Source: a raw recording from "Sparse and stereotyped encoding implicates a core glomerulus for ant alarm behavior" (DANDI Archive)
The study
The authors image odour-evoked calcium signals in the antennal lobe, the brain's first smell centre, of living clonal raider ants (Ooceraea biroi), using alarm pheromones, general odorants and a paraffin oil control. They ask how alarm pheromones are represented across glomeruli and how alike this is between individuals.

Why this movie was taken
It is one of many recordings, from the unilateral alarm pheromone set, and was not chosen for what it shows. A worker 98-104 days into adulthood (ObirOrco-QF2, 15xQUAS-GCaMP6s) received 12% 4-methyl-3-heptanol from 2.3 to 7.3 s. GCaMP6s in olfactory sensory neuron axons brightens as calcium rises. Right antennal lobe; up is lateral, right is anterior, though the picture may be rotated or mirrored. Left: fluorescence, dim planes brightened. Right: rise over the first two volumes, black 0% or less to white +150%; falls are not shown. Two-photon, maximum projection of 8 of 33 planes (35-140 µm deep), so depths overlap. Sideways movement was corrected per plane; depth drift and bleaching were not, and movement can cause speckle, patches or bright edges at right. 40 volumes, about 1.2 s apart, 0-47.18 s; 0.385 µm per pixel.

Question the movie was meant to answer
Does calcium in the antennal lobe change around the odour pulse, and if so where, when and for how long?

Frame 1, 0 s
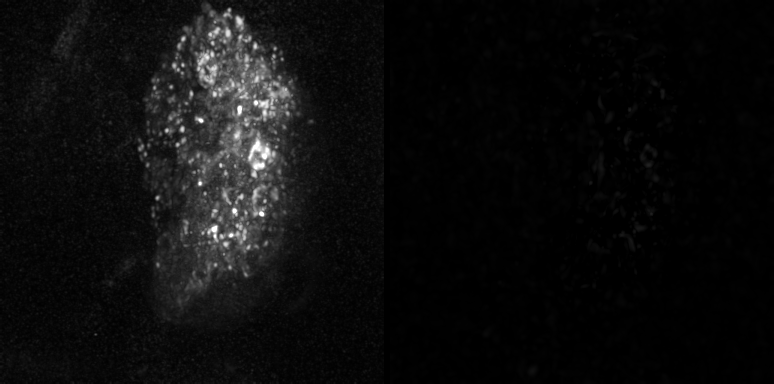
The antennal lobe is resting here, before any odour arrives. Olfactory sensory neurons run from the antenna into this lobe, and in insects generally those sharing an odorant receptor converge on the same glomerulus, where they contact projection neurons and local interneurons. Clonal raider ants have roughly 500 glomeruli. Odorant binding opens receptor–Orco channels, and the resulting spikes let calcium into the axon terminals, where it triggers transmitter release. GCaMP6s follows that calcium in Orco-driver neurons only, so the lobe's other neurons go unseen.

The sensory axons outline an elongated lobe, with labelled neuropil crowded with bright puncta. Some puncta are probably axonal swellings, though reporter aggregates or autofluorescence are possible. A few ring-like profiles, the clearest midway along the lobe's anterior side, probably mark glomeruli whose sensory terminals concentrate at the rim. Brightness at rest mixes reporter amount with resting calcium, so bright spots are not necessarily active ones.

The rise map is almost black, with faint traces around that ring and scattered puncta. This volume helps define the baseline, so a dark map is expected and cannot exclude steady firing. From 2.3 s, the alarm pheromone 4-methyl-3-heptanol will test which glomeruli respond, and for how long.

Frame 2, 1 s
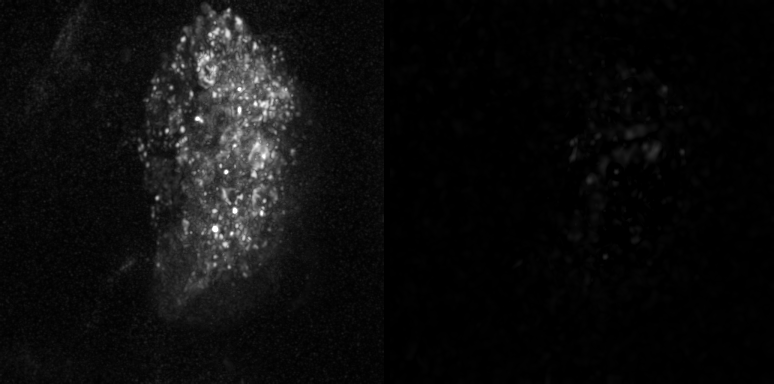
The antennal lobe is still without odour, so the faint changes midway along it cannot be a response to the alarm pheromone. The ring-like glomerulus on the anterior side has lost its sharp, bright rim and looks more diffuse. Beside it, patches of neuropil rise weakly in a band across the lobe, while some puncta fade and others appear.

Such a mixed change within about a second fits the imaged planes sitting at a slightly different depth of the brain, which brings different parts of the sensory axons into view. Other recordings from this same ant also begin with puncta changing between their first two volumes, so the tissue or the focus settling at the start of a recording is a likelier cause than a chance movement of the ant. Spontaneous firing of the olfactory sensory neurons could also contribute, since insect receptor neurons often fire without odour, but one volume cannot separate the two.

Because the baseline uses only these two volumes, a structure that dims now would have appeared as a rise at 0 s, as the ring did. Their difference therefore gives a rough noise level: a convincing odour response should be stronger, fill a glomerulus and outlast one volume.

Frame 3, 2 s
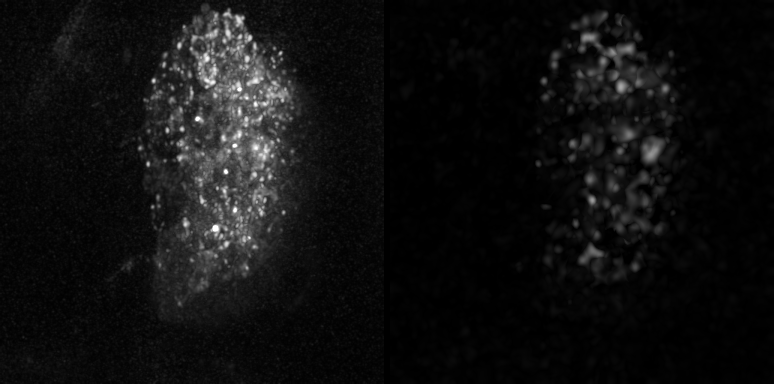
The antennal lobe now shows rises along almost its whole length, but probably because the brain sits at a new depth rather than because the sensory axons have all responded. More than a third of the bright axonal puncta gain over a quarter of their brightness within one volume, while the lobe as a whole brightens by only about 4%. This volume falls at about 2.4 s, just as the alarm pheromone pulse begins, so odour delivery, receptor transduction and GCaMP6s leave almost no time for a response. Two other recordings from this ant, one with this odour and one with 4-methyl-3-heptanone, take the same step at the same volume, as expected of settling early in a recording, although a jolt when the odour valve switches is also possible.

The rises are mostly scattered puncta and small irregular patches, and in the fluorescence the puncta have rearranged. Axons carried into the imaged planes would give this mixture; selective receptor activation should instead fill particular glomeruli.

The broadest, among the strongest, is on the anterior side, where the ring-like glomerulus had turned diffuse. It was already rising weakly before odour, so its onset cannot be the pheromone's doing. These changes exceed the noise level I took from the first two volumes, which therefore understated movement; an odour response should now add to this step with an onset of its own.

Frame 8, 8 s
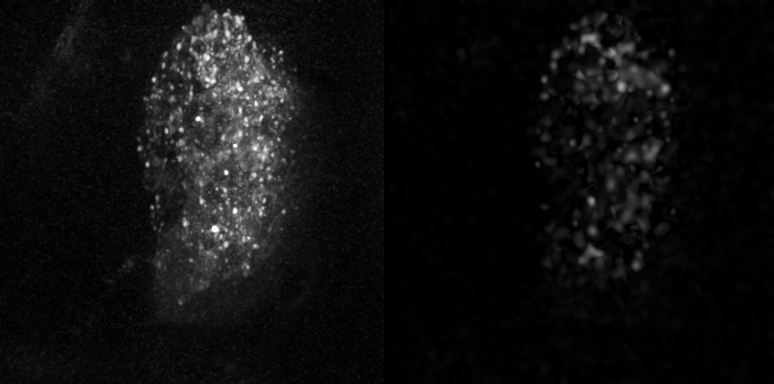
The antennal lobe shows no clear glomerular response during the alarm pheromone pulse. Most rises seen at about 2.4 s stay in the same places, and between successive volumes the other axonal puncta hardly change, as expected if the brain shifted once and then held its new depth. Persistence alone is therefore a weak test; onsets matter more.

The broad anterior patch, at the ring-like glomerulus, stays strong to about 6 s and is some 40% weaker by 8.5 s. In another recording of this same ant, 4-methyl-3-heptanone brightens glomerular tissue at about this place between 5 and 10 s. Nothing comparable is added here, so those axons were probably not strongly driven. A diffuse patch near the lateral end, on the anterior side, strengthens from a rise of about 20% to 35% at 6 s and then eases. Slow sensory-axon activation is possible, but so is drift.

The clearest new event comes at about 8.5 s, just over a second after the nominal pulse. One compact focus starts to rise beside the posterior edge of the broad patch, and a fainter one near the medial end. The heptanone response is still building at this time, so these onsets are not too late for odour. In other work on this ant, alarm pheromones activate only a few glomeruli [PMC11265976], so responders could also lie outside these planes.

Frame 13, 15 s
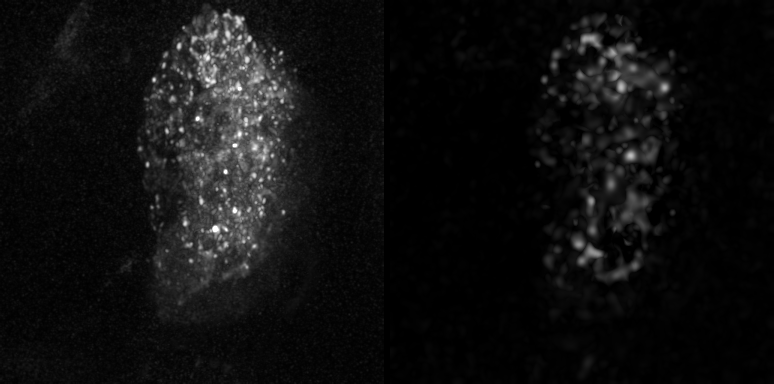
Two small groups of sensory axons brighten in the antennal lobe just after the alarm pheromone pulse, and they are the best-timed candidates for an odour response so far. One lies midway along the lobe, beside the posterior side of the broad anterior patch. It is already partly raised at about 8.5 s, reaches a rise of about 110% by 9.7-11 s and is only somewhat weaker by 15 s. The other, near the medial end, starts in the same volume, builds to about 70% by 13 s and then holds.

Each focus is only about 4 µm wide and is matched by brighter puncta in the fluorescence, so it probably involves a few axonal swellings rather than a whole glomerulus. Across the rest of the lobe, almost no puncta change as these foci turn on, so a further depth shift is unlikely and a local calcium rise is the better reading. Its cause is open. Odour fits, because in another recording of this ant whole glomeruli respond to 4-methyl-3-heptanone with onsets at 5-8 s, peaks near 10 s and slow decay. Spontaneous firing fits too, and in a repeat with this same odour neither place brightens.

The diffuse lateral patch persists nearly 8 s after odour without a clear decline. Since the heptanone responses also outlast the pulse, that alone does not rule it out.

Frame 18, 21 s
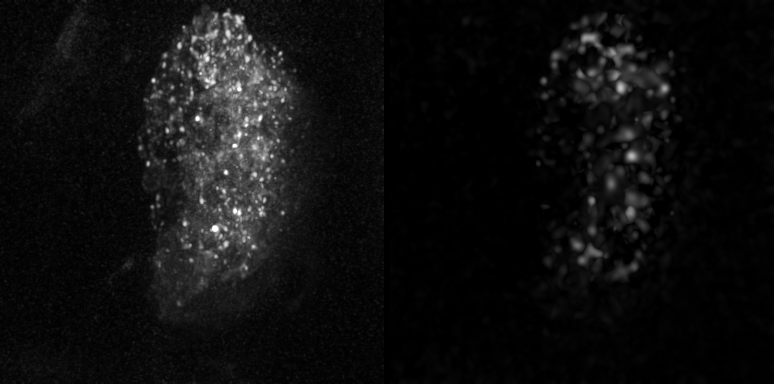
More than 13 s after the alarm pheromone ended, the two axonal foci that turned on after the pulse are fading only slowly, and the antennal lobe shows no coordinated glomerular response. The focus midway along it flickers, peaking again at about 16 s and dipping and recovering in alternate volumes, but its trend is downward, to roughly three-quarters of its peak by 21 s. The focus near the medial end declines over the same time. Such a slow fall is longer than GCaMP6s decay alone usually gives, so those axons would have to keep firing at a falling rate; the flicker may be slight movement, sampled once per volume.

A further small focus, in the medial half on the anterior side, strengthens from about 17 s and stays raised, with brighter axonal puncta at that place. It builds gradually, without a change across the rest of the lobe, so spontaneous firing or very slow local drift could explain it.

The broad anterior patch at the ring-like glomerulus has fallen to about a quarter of its early strength by 21 s. Its steady decline, from a rise that began before odour, fits slow drift better than odour-driven calcium. The lateral patch persists with little decline.

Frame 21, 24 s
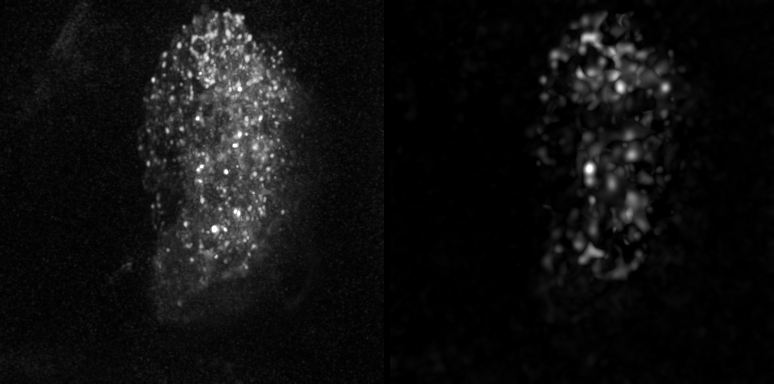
A new, very local rise appears on the posterior side of the antennal lobe, about midway along it, too late to be a direct response to the alarm pheromone. It is absent at about 22 s, strong by 23 s, nearly 16 s after odour ended, and stronger still at 24 s. It consists of two touching foci, matched in the fluorescence by a pair of bright puncta rather than by glowing neuropil, so it probably involves a few axonal swellings and not a whole glomerulus of sensory axons firing together.

A spontaneous calcium rise in those axons is the likelier cause. The pair gains about 60% and 30% in brightness within one volume, while none of the other puncta across the lobe gains as much as a quarter, and a depth shift should have changed many of them; only a very local displacement remains as an alternative. Axons in this lobe can therefore brighten abruptly without odour, which weakens the case that the two foci that rose just after the pulse were odour-driven.

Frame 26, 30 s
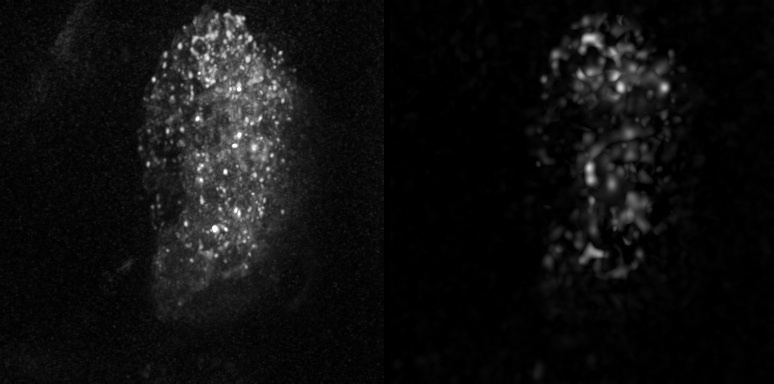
The posterior pair of axonal foci and the two foci that rose just after the pulse are fading while the rest of the antennal lobe keeps nearly the same pattern, so 22 s after the alarm pheromone ended there is still no coordinated glomerular response. Of the posterior pair, the more lateral focus stays strong to about 25 s and then dims over several volumes until it roughly matches its neighbour, and its axonal punctum dims with it. Calcium falling in a few axonal swellings could do this, but it is slow for GCaMP6s alone and would need tapering firing; slow drift of the puncta out of the sampled depths is the alternative. The focus midway along the lobe and the one near the medial end each lose about 40% over the same interval.

A thin curved band now runs from the posterior pair toward the anterior side. It is visible at about 25 s, weaker at 27-28 s and clear again by 30 s. Its shape suggests an axon bundle or the border between glomeruli rather than a filled glomerulus, and its flicker favours small depth movements. The lateral patch persists with little change.

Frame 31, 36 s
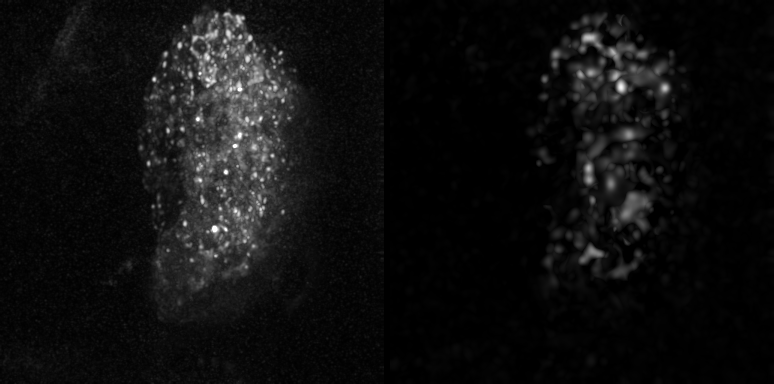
The antennal lobe settles into a nearly fixed pattern, and almost 29 s after the alarm pheromone ended no group of sensory axons switches on or off together. The foci near the lateral end and the lateral patch barely change. That stability fits a lasting shift in depth better than odour-driven calcium, which should have declined by now unless those axons kept firing.

A patch in the medial half of the lobe, well medial to the ring-like glomerulus and about 13 µm across, is now the broadest rise. It is large enough to be a glomerulus, weakens at about 34 s and is strong again at 36 s. Spontaneous bursts in its sensory axons could produce such swings. However, at 34 s the rises dim slightly along the whole lobe and the puncta look a little more like they did at the start, and the thin curved band weakens and recovers too. Shared timing favours slight brain movement, so I would not count the patch's swings as a response.

Of the two posterior foci, the more lateral brightens slightly at 31 s and then loses nearly a third by 36 s, with no new onset.

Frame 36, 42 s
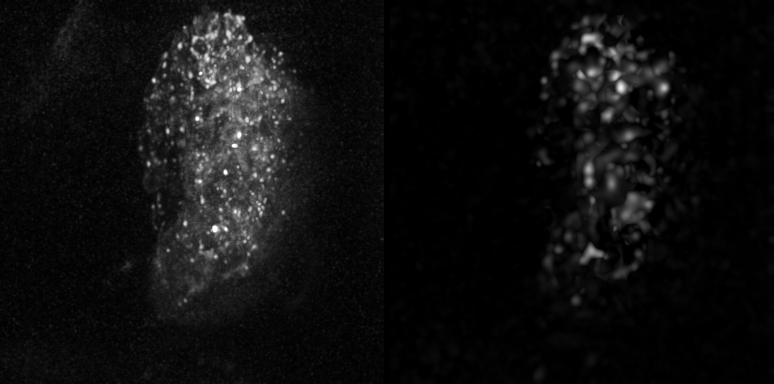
Two more small groups of axons brighten in the antennal lobe, about 33 s after the alarm pheromone ended, too late to be a direct response to it. A compact focus between the curved band and the lateral patch begins to build at about 38 s, is distinct by 40 s and strongest at 42 s, with a brighter axonal punctum at that place. At about 41 s a smaller focus appears in the dim neuropil at the medial end, matched by a newly distinct punctum, and stays raised.

The other puncta along the lobe keep their places and brightness through these onsets, so local calcium rises, probably from spontaneous firing of a few sensory axons, are likelier than another shift of the whole brain. The slow build of the first focus over about 5 s would need gradually increasing firing; a slow local displacement of one axon could look the same.

The lateral patch weakens only slightly and looks a little more broken up, within the range of its earlier fluctuations, so this does not mark odour offset. The patch in the medial half and the two posterior foci still persist.

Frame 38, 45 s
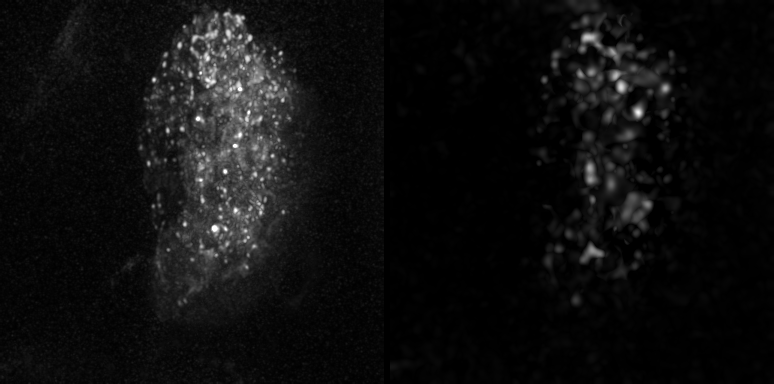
A compact focus switches on in the lateral half of the antennal lobe, medial to the lateral patch on the anterior side, but about 36 s after odour offset it cannot plausibly be a direct response to the alarm pheromone. It is absent at 42 s, reaches a rise of about 115% by 44 s, and is still strong at 45 s, with a more distinct axonal punctum at that place. When it turns on, almost no other punctum changes, so a spontaneous calcium rise in a few sensory axons is more likely than a shift of the brain. The focus that had built up nearby over the previous seconds is meanwhile fading.

A broader change follows one volume later. By 45 s the rises weaken by about a quarter along the whole lobe, including the patch in the medial half and the posterior foci, the curved band sharpens at 44 s and then fades, and a faint rise appears just beyond the lobe's lateral edge. Dimming shared by so many unrelated places fits the brain starting to move in depth, not a calcium fall in particular glomeruli. The diffuse lateral patch looks more filled at 45 s than at 42 s but no stronger, so this is neither a new response nor a delayed offset.

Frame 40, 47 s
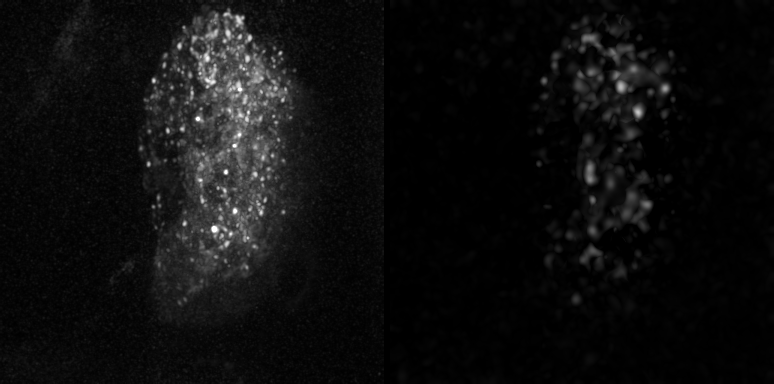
The antennal lobe ends the recording, almost 40 s after the alarm pheromone stopped, by drifting partly back toward its starting depth. By 46 s rises along the whole lobe have fallen by roughly 40% from their level at 44 s, whereas the fluorescence falls only about 3% and its puncta again look more like the first volumes. This is the largest rearrangement since about 2.4 s. A calcium fall in one glomerulus would not dim the whole lobe together, so the weakening of the patch in the medial half is probably movement too. The compact focus that appeared at 44 s dims only by about a quarter; continued firing in a few axons would explain that.

Over the whole movie, no glomerulus-sized rise begins and ends with the odour. The best-timed changes are the two small foci that turned on together at about 8.5 s and faded over some 30 s, but similar foci later appeared without odour, so I cannot call them odour-evoked. That does not show the ant failed to detect 4-methyl-3-heptanol: responding glomeruli may lie in the 25 planes not shown, weak responses may be hidden by movement, and calcium falls are invisible in this map.

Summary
Olfactory sensory neurons carry odour information from the antenna into the antennal lobe, where axons sharing a receptor generally converge on one glomerulus. Spikes raise terminal calcium and trigger transmitter release, and GCaMP6s reports that calcium only in Orco-driver axons.

At 0 s the resting lobe contained many axonal puncta and a few ring-like glomerular profiles. The anterior ring became diffuse by 1 s, before odour, and rises covered much of the lobe by 2.4 s. The same step opens two other recordings from this ant, so it is probably a settling in depth. The lobe then held still while small foci of a few axons turned on: two at about 8.5 s, others at about 17, 23, 38-40, 41 and 44 s. At the abrupt onsets almost no other puncta changed, so these are more likely local calcium rises than shifts. The rise at the ring faded steadily through the movie, and a separate patch in the medial half was the broadest rise at 36-45 s. By 46 s rises fell by roughly 40% along the whole lobe as its pattern became more like the start, so the brain probably drifted partly back.

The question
The movie answers this only partly. Fluorescence changes around the pulse, but no glomerulus-sized rise follows the odour. The widespread rise at 2.4 s came within about 0.1 s of pulse onset and recurs in this ant's other recordings, so it is not a response. The lateral patch strengthened slightly at 6 s but stayed to the end, and remains a weak candidate.

The best-timed candidates are two foci about 4 µm wide, one midway along the lobe and one near the medial end. They began together at about 8.5 s, peaked at rises of about 110% and 70% by 10-13 s and faded over some 30 s. Their lateness does not exclude odour: with 4-methyl-3-heptanone, whole glomeruli of this same ant began to brighten at 5-8 s, peaked near 10 s and decayed slowly. But neither focus recurred in a repeat with 4-methyl-3-heptanol, similar foci arose here long after odour, and each is smaller than those glomerular responses. Odour and spontaneous firing therefore cannot be separated from one trial. Nor did the places that responded to heptanone brighten clearly here. Other work finds that alarm pheromones activate only a few of the roughly 500 glomeruli [PMC11265976], so a response could lie in the 25 planes not shown, be hidden by movement, or be a fall.

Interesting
1. The sensory axons form ring-like profiles, clearest anteriorly at 0 s and near the lateral end in later frames. Terminals may occupy the glomerular rim while other neurons fill the core. I am moderately sure of the rings, less of this reading. Synaptic and projection-neuron labelling in the same glomeruli would test it.

2. Puncta crowd most of the lobe but are sparse in its dim medial end. They could be axonal swellings, reporter aggregates or age-related autofluorescence, and the medial axons could express less reporter or lie deeper. That some brighten abruptly suggests that at least those are axonal. Young workers, unlabelled siblings and GCaMP antibody staining with a synaptic marker would separate these.

3. Small foci brighten abruptly without odour, for example a touching posterior pair at 23 s and a single focus at 44 s, and last for seconds. Spontaneous firing of a few sensory axons is my leading guess. Spontaneous calcium events are known in the sensory neurons of this ant's pupae [PMC13733831]; whether they persist in adults is not shown there. Very local displacement is the alternative. Faster imaging with a calcium-insensitive red reporter, repeated without odour and after silencing the antennal nerve, would distinguish them.

